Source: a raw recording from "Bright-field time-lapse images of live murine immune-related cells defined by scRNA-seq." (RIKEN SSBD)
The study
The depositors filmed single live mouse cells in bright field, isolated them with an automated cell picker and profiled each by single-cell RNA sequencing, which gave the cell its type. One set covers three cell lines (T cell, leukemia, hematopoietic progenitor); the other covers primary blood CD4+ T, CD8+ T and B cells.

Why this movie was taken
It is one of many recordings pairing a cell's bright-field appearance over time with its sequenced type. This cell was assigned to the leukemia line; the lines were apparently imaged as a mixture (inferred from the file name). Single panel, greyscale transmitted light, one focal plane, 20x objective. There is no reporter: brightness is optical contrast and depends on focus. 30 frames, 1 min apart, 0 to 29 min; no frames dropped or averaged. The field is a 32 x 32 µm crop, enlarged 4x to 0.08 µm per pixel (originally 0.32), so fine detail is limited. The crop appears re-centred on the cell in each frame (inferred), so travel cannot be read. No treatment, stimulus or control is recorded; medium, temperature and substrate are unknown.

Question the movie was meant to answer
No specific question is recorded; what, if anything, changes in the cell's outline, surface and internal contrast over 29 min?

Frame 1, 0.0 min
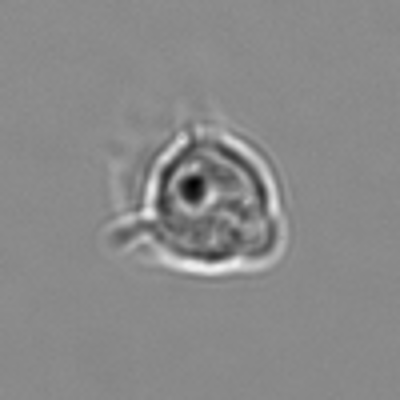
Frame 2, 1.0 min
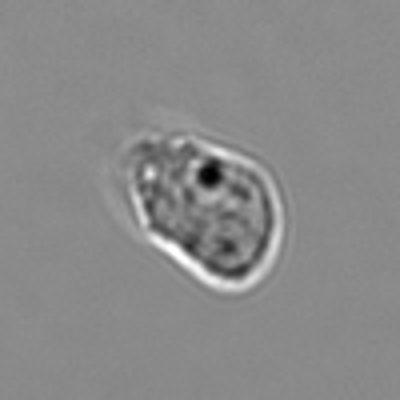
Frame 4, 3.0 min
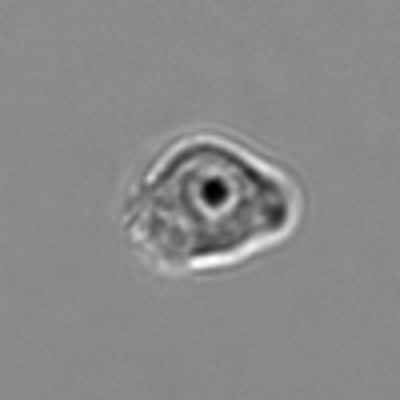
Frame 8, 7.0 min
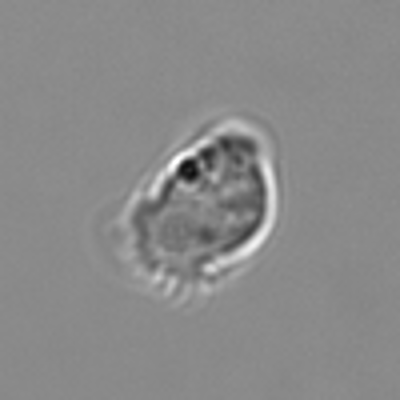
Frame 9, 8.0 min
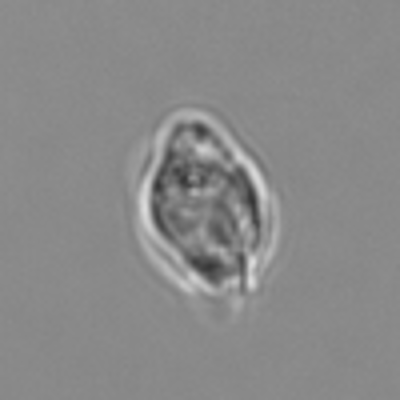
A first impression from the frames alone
Pauses and stretches may recur about every 7-8 min. The notes list pauses but not their spacing. From the measured steps, the cell is slow at about 1-4, 10, 18 and 24-25 min. It is most stretched at about 6, 13, 20 and 26-28 min, between the pauses. Both series repeat roughly every 7 min, as though one clock drives a cycle of stretch, rear catch-up, compaction and a new front. In other motile cells, excitable actin or Rho-myosin circuits and membrane-tension feedback can produce minute-scale cycles. Inference: this cell may alternate runs and reorientations with a preferred period rather than at random. With only four pauses, and other elongated frames (8, 16, 22 min) between the peaks, chance remains a serious alternative.

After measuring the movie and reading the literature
Seven-minute run-and-pause rhythm: suggestive, not proven
One crawling mouse leukemia cell slowed down four times in half an hour, about 6 to 8.5 minutes apart, and was longer while running than while pausing, but four pauses in one cell are too few to show an internal clock.

This leukemia cell is a fast amoeboid crawler. Although the crop follows it, faint background mottle moves past, and matching that texture recovers the path: 170 um in 29 min, 85 um net. The steps are reliable: two still cells give 0.3-0.4 um/min, mismatched backgrounds correlate less than any real pair, and disjoint rows agree.

The reader's slow times are right. Four slow bouts centre on 2.5, 9.5, 18 and 24 min, spaced 7, 8.5 and 6 min. The long frames are mostly right: 6, 14 (not 13), 20 and 26-28 min. But the cell also slows at 21.5 min and stretches at 12, 16 and 22 min.

Is it a rhythm? The evidence against comes first. A rhythm fitted to one half does not predict speed in the other (r -0.12, 0.06), though length and area carry over weakly to moderately (0.20-0.58). The best period moves from 7-8.5 min to about 6. Speed alone fails against short-memory noise (p 0.14; 0.29), and trough spacing is no more regular than chance. None of the other movies, of which only two show cells moving enough for a fair test, convincingly repeats it.

In favour, speed, length and area all fit best at 7.0 min, explaining 35-46% of variance. Jointly they beat shuffled frames (p 0.003-0.008) and a short-memory model (p 0.008), and no single bout carries the result. But these measures are correlated and the pattern was picked from the data testing it. A strong 7-min cycle would have been detected; a weak one often would not.

The better-supported fact is simpler: this cell is long while moving and compact while pausing (r 0.70, above all 26 circular shifts). Even that was weaker in one other cell and not shown in two. An apparent tendency to turn near slow steps disappears as a significant effect once steps under 2 um are removed.

Such behaviour is ordinary for leukocytes. Mouse T cells in collagen run and stop, are longer when running and cycle in shape every 100 s or so (PMC9090490). CLL cells switch between round and polarised forms within 20 s (PMC3995717). I found no 7-min cycle in print, and the record reports no motility.

My reading is irregular run-and-pause crawling (about 70%), with a noisy 6-8 min cycle as main rival (about 20%). Aliasing is unlikely for speed, because minute-long displacement averages a faster cycle away. Excitable actin or Rho-myosin is untested: nothing here reports actin, myosin or tension.

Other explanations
1. Noisy, drifting 6-8 min contractile or polarity cycle in this cell: about 0.2. For: joint test, robustness. Against: four cycles, drift, failed speed prediction, no repeat. A strong cycle would nearly always be detected (power 0.97-1.0 at 60% of variance); at 40% 0.61-0.80, at 20% 0.21-0.30, so a weak one stays open.
2. External stop-start cues (obstacles, substrate patches, flow): about 0.05, not separable. A faint dark arc at the top of the 22-min frame may be an out-of-focus object or background; outside the cell no strong feature was measured (at most 3.6 grey levels).
3. Aliasing of a faster cycle by 1-min sampling: about 0.03. A 70-s cycle would alias to 7 min (arithmetic). Minute-long displacement keeps only about 16% of such an oscillation, so the fitted 2.7 um/min would need about 16 um/min. Shape snapshots alone do not exclude it.
4. Cropping, registration or segmentation artefact: about 0.02. Still-cell controls, mismatch null, split rows and six thresholds (6.5-7.0 min) argue against. Frames were not averaged or dropped (metadata). Shape change moves the centroid, but crop-only speed gives r 0.68 with length; that crop is itself centred on the cell, so part of the coupling could still come from this. Focus could alter area.

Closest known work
Nearest: PMC9090490 (passages read), mouse CD8 T cells in 3D collagen. Same: run-and-stop migration, cells longer and thinner when running, periodic shape cycles with uropod retraction and speed oscillation. Differs: period about 100 s, run/stop separating at about 150 s, primary T cells in 3D, lattice light-sheet. Left as new: only a possible 6-8 min spacing in one leukemia-line cell.
PMC3995717 (passages read): CLL lymphocytes. Same: leukemic cells alternating round and polarised forms in random-walk amoeboid motility, called 'periodic transition'. Differs: transitions within about 20 s, no period measured in the passages read, human primary cells.
PMC5980085 (passages read): 3T3 fibroblasts. Same: movement tied to extension and contraction, shape change at turns, back-and-forth not periodic. Differs: about 10-50 um/h; speed follows the rate of elongation, not elongation.
PMC7380942 (abstract only, not opened): Rho/Rac oscillations in migrating cells.
PMC6627020 (abstract only, not opened): oscillating accelerations through pores.

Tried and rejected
Re-centring makes speed unreadable: rejected. Wrong registration matches: rejected. Regular pause spacing as independent proof: depends on definition, P 0.58-0.60 for troughs, 0.03-0.08 for 35% bouts. Same period in both halves: no. Prediction of speed across halves: no. Turning at slow steps: lost when steps under 2 um are dropped. Repeat in other motile cells: no. other4 frames 22-26 are affected by a neighbour, so its clean 20 steps were used. High-gain view saturated and was uninformative about neighbours. No published 7-min leukocyte cycle found in ten searches; not proof of absence.

